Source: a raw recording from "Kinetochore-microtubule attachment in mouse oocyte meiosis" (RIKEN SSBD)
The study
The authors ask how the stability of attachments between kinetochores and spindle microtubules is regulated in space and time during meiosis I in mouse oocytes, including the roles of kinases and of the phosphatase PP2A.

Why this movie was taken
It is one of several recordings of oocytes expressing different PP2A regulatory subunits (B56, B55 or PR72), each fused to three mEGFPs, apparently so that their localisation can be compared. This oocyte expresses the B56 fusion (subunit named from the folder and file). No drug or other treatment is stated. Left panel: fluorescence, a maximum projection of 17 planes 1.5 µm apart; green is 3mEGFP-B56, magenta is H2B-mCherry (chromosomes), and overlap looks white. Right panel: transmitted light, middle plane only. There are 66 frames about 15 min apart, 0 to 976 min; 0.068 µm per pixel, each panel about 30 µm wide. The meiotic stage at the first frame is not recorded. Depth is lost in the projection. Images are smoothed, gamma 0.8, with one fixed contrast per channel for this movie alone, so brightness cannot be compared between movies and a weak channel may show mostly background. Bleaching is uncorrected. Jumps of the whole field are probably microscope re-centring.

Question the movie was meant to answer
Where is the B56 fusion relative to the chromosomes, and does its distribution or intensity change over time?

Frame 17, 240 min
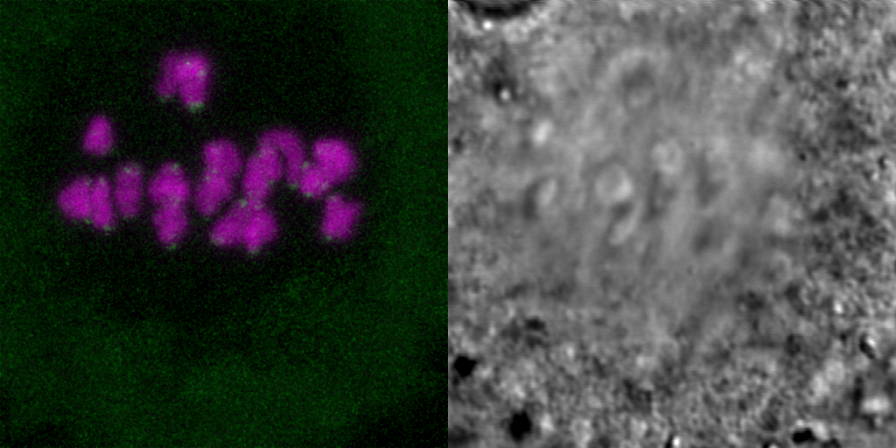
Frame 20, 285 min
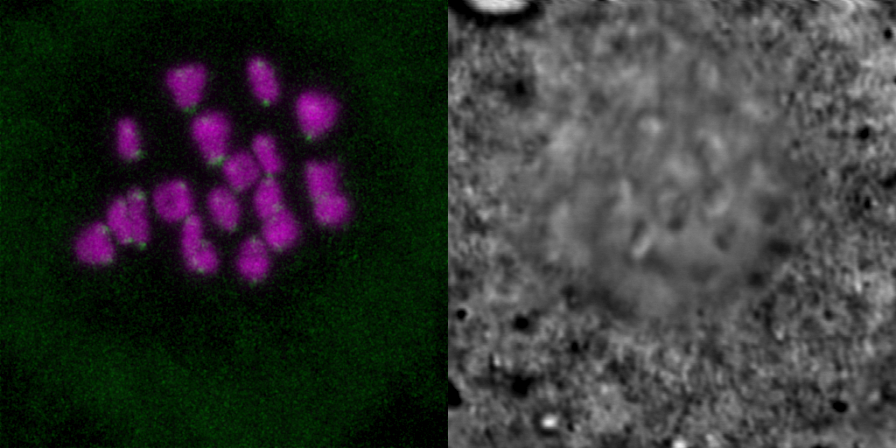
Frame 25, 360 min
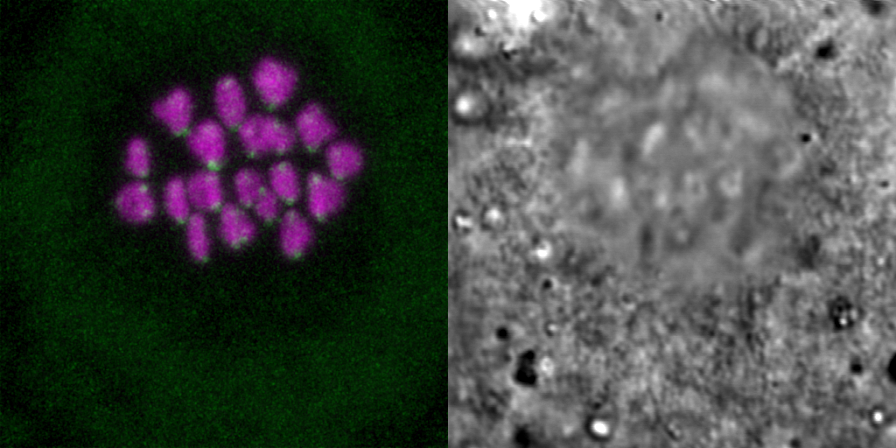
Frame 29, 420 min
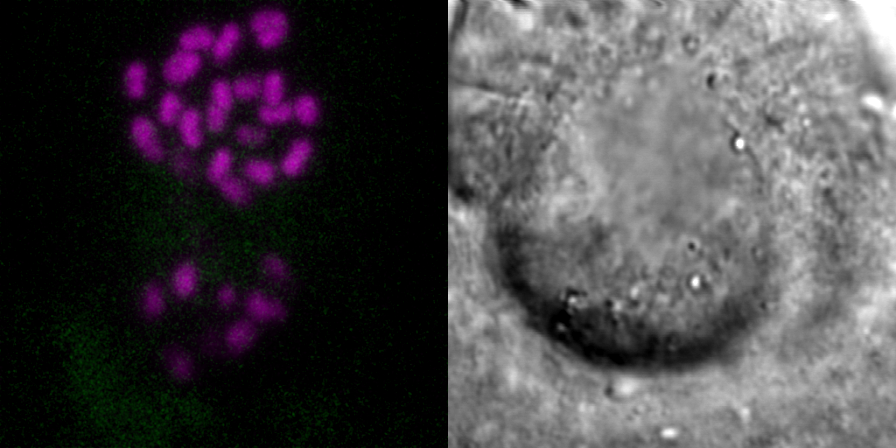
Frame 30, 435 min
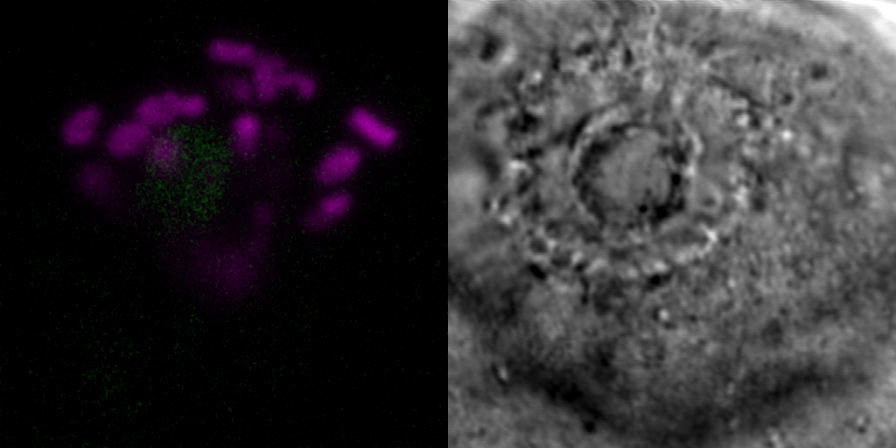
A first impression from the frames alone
B56 is brighter at the same-facing end of many bivalents, as if one spindle side were favoured. Seen: from about 285 to 360 min, and less clearly at 390 min, many separate bivalents carry their strongest B56 focus on the end facing the same direction. That end is often the narrower, drawn-out one; the opposite ends carry weaker foci. The notes record unequal ends but not a shared direction. Established: opposite ends of a bioriented bivalent hold the homologous kinetochores facing opposite poles, and spindle asymmetry related to the cortex is known in mouse oocytes. Inference: one side of the spindle may recruit or retain more PP2A-B56, because tension, kinase activity or attachment state differs between the poles. Tilt of the spindle, with one set of ends deeper in the oocyte, is a serious alternative. The two ends are only a few micrometres apart, so depth loss would have to be steep.

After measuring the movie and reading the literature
Colour-channel shift mimics one-sided B56 on chromosomes
In this oocyte the lower ends of the chromosome pairs look greener because the green image sits about 0.27 µm below the magenta one: the lower end is greener relative to magenta in 103 of 131 measurements before alignment but 67 of 131 after it, and green brightness alone shows no clear common direction, although a difference of up to about 20% cannot be excluded.

Depth could not be tested. Both colours are maximum projections, the spindle is tilted, and there is no cortical marker, so the decisive test of unequal recruitment between poles is missing.

In metaphase I the two ends of each bivalent face opposite poles (established). If one side of the spindle drew in more PP2A-B56, the brighter focus should point the same way on most bivalents. The colour merge suggests this, with green tips on the lower ends. In green alone both ends carry foci, and the lower is brighter in 51 of 98 bivalent-frames in frames 20-25 and 74 of 131 in frames 20-27 (p = 0.10). Linked in time, it is 33 of 56 track pieces (p = 0.23). The brighter end is the narrower one in 51 of 98. L21, the one good replicate, gives 51 of 111.

The overlap with chromatin is directed. The lower end is greener relative to magenta in 103 of 131. Green lies below H2B in 104 of 119 usable bivalent-frames (median 4 px, 0.27 µm) and in 29 of 29 meiosis II frames, where the offset runs mostly within the plate and does not follow its angle. Correcting MI by the offset measured in meiosis II gives 73 of 131; 4, 1 px gives 67 of 131; overcorrecting reverses it to 40 of 131. So the one-sided green is removed by registration. That the offset is instrumental is inferred; no calibration image exists.

Several measurements lean the other way. Mean green over the lower end is higher in 88 of 131. The registered raw signal still leans down (p = 0.02-0.04; 0.008 at 5 px), and frame 27 stands at 15 of 18. Repeated measures of 20 bivalents inflate these values: over pieces p = 0.08, and the range reaches about 20%. Tilt could produce such a residual. The offset was unstable in early MI frames of L21 and unusable in L3.

Ends of single bivalents differ, keeping sign in 41 of 59 links; the cause is untested. 

The record's abstract reports progressive B56 recruitment independent of stretching; the full paper was not available. Mouse MI spindles do have unequal sides (PMC6063951), but this oocyte gives no good evidence that B56 follows them. Nothing new remains except a small untested residual. Practically, B56 position against H2B in this movie is uncertain by about 0.3 µm until the channels are registered.

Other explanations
1. Spindle tilt with depth-dependent loss: bivalents spread as a disc and one anaphase set is dim, so tilt is seen, but its effect on brightness is untested without z-stacks. It could explain the small residual and frame 27. About 8% as the main cause.
2. More B56 on one spindle side: needs a common direction in green alone; found 51/98, 74/131 and 33/56 pieces. A bias well above 20% is unlikely; a smaller one is not excluded. About 5%.
3. Differences between single bivalents (attachment, tension, centromere size, overlap in projection): the ends differ and tend to keep their sign (41/59), but the cause is untested and there is no common direction. This is not exclusive of the main explanation.
4. Diffuse chromatin green or bleed-through hiding weak upper foci: the H2B-corrected bias of 85/131 falls to 74/131 (p = 0.048) after registration, so mostly the shift itself.

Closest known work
PMC6063951 (opened, passages): nearest paper opened. Same: a difference between the two sides of the mouse MI spindle. Different: it reports more centromere-kinetochore stretch and more tubulin and MTOCs on the cortical side, with markers of that side; the passages read do not measure B56. Nothing is left as new here beyond an untested small residual.
PMC6398977 (opened, passages): B56 isoforms differ between centromere and kinetochore in HeLa cells; no spindle-side comparison in those passages.
PMC5764572 and PMC5954143 (not opened, abstracts): channel shift must be corrected before two-colour positions are compared; the same kind of artefact.

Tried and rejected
First segmentation kept only 2-8 bivalents per frame and was discarded. Axis scan made no large difference. Unregistered H2B subtraction and difference-of-Gaussians gave a weak downward bias. A position trend (lower brighter in 33/49 in the top half, 18/49 in the bottom half, rho -0.20, p = 0.047) points inwards from both halves; not pursued. Shifts of 3, 4 and 5 px: 3 and 4 roughly balance the edge distances, 5 overcorrects. Raw counts also depend on the shift, since moving green changes which pixels fall in each end: 81/131 at 8 px.

